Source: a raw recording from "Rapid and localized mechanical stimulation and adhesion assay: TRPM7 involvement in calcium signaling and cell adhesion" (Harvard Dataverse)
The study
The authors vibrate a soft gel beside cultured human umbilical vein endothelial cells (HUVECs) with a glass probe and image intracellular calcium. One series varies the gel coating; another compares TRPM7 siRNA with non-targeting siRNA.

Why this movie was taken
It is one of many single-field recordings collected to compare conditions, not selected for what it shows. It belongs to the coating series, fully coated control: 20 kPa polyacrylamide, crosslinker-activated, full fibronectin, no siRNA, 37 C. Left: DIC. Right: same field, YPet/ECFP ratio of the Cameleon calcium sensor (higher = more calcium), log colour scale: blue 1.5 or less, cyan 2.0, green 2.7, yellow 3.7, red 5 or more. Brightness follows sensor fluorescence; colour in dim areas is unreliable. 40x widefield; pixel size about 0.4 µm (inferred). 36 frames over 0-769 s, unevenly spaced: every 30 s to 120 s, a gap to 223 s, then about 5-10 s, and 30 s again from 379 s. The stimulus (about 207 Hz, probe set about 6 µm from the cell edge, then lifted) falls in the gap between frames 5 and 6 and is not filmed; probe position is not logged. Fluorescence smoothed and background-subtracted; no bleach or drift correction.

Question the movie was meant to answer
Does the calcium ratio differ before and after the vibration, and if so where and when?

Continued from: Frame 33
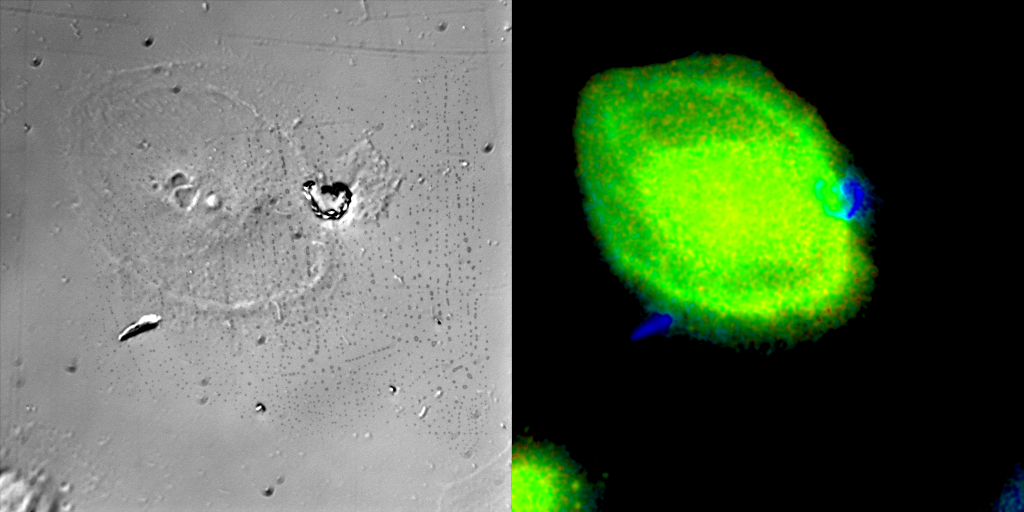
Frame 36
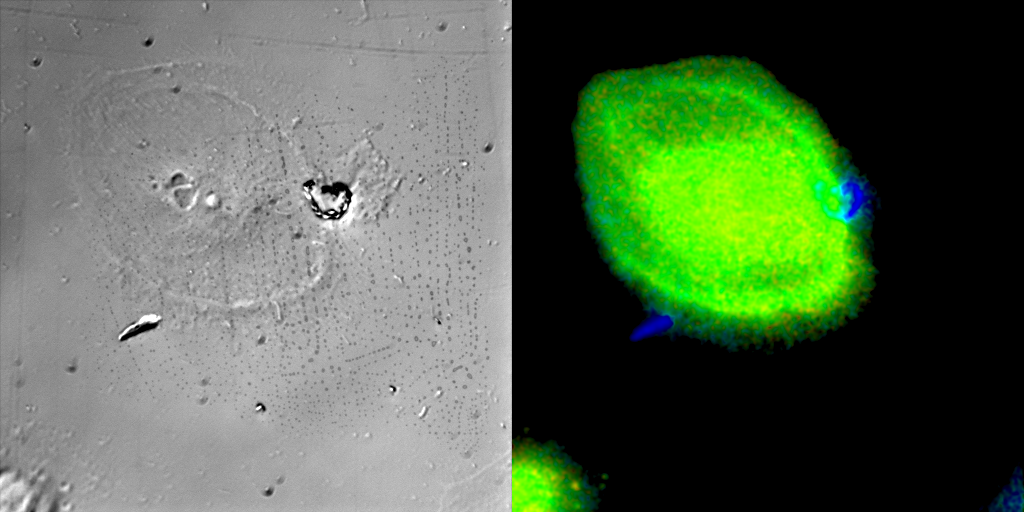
The endothelial cell has nearly restored its resting calcium, with removal still slightly ahead of supply. Over about 90 s by the schedule, the central Cameleon ratio eases from about 3.3 to 3.2 and the lower ridge band from 3.1 to 3.0, while the upper and left margins stay near 2.8 to 2.9. Each step is close to flicker, but the steady direction, with the neighbour flat, favours slow pumping toward the set point over the reset resting level I raised earlier. Recovery is not uniform: the left of the centre is within about 3 percent of its starting ratio, whereas the right of the centre is still about 10 percent above and the lower right about 15 percent above. About nine minutes after the first post-stimulus frame, no second rise has been seen.

So calcium does differ before and after the vibration: it rose across nearly the whole cell, fell first at the upper and left margins, and lingered for minutes in the centre and lower right. The unfilmed onset leaves the starting site and the entry route, TRPM7 or otherwise, unresolved. The steady neighbour suggests a local response. The lower lamella also retracted and has regained only about 3 to 4 µm, so this shape change has outlasted most of the calcium signal, while the other margins show no clear detachment.

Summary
Resting endothelial cells keep cytosolic calcium low with pumps in the plasma membrane and endoplasmic reticulum. Gel motion can reach them through fibronectin-bound integrins; in earlier HUVEC work with similar vibration, a whole-cell rise needed both calcium entry and IP3-driven store release [PMC3203865]. From 0 to 120 s (schedule times), this HUVEC held a steady Cameleon ratio, 2.9 to 3.0 centrally. By 223 s, the first frame after the vibration, nearly the whole cell read 5 or more, with the upper rim filling last, by 229 s. Clearance was evident by 242 to 250 s. The upper and left margins fell to about 3.0 to 3.1 by 269 s, while the centre was still near 4 around 289 s, 3.5 at 469 s and 3.2 at 769 s, slightly above rest. This fits pumps outpacing supply quickly, then slowly as calcium fell. Meanwhile the lower lamella retracted: its edge moved in by about 14 µm between 223 and 279 s, held for over a minute, then regained only 3 to 4 µm. The upper and left margins stayed put, so adhesions there probably held.

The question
Yes, calcium differs before and after the vibration, but the movie answers only partly. The first five frames (0-120 s) are steady. Frame 6 (labelled 110 s, about 223 s by schedule) is at the top of the scale almost everywhere, and frame 7 (132 s label) still is. The frames labelled 176-264 s show clearance from the upper and left margins first, with the centre and the lower right by the ridge slower. Those labelled 549 and 769 s show the slow return. The filming gap hides the onset, starting site and possibly the peak, and saturation hides early gradients. The late-filling upper rim and the disturbed lower lamella hint at a start on the lower side. One cell without an unvibrated control cannot prove cause or identify TRPM7. Three other fully coated recordings also rose, each strongest toward one part of the cell, and one on an uncoated gel did not, but these are single examples. The neighbour did not rise; it drifted from 3.5 to 3.1, so bleaching may contribute to the late decline.

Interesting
First, the lower lamella retracted, fastest as calcium began falling, leaving fine lines that look like retraction fibres and a dim rim of sensor. I am confident of the retraction, less of its cause: myosin driven by calcium–calmodulin, or adhesions weakened by the vibration. Film myosin light chain and a membrane dye, measure traction, and inhibit myosin or ROCK.

Second, recovery was regional, with the centre and lower right slowest. Thick cytoplasm, the nucleus or sustained entry could explain this. I am confident of the order, unsure of the cause. Combine confocal imaging, a nuclear marker and a less easily saturated sensor, with external calcium removed or SERCA blocked.

Third, the vacuole-like bodies became more angular between the first and last frames, shifting by only about half a micrometre relative to nearby debris. Cytoskeletal tension or changing vacuole volume could do this, but focus change is possible; confidence is low. Image labelled membranes in z-stacks, with and without vibration.

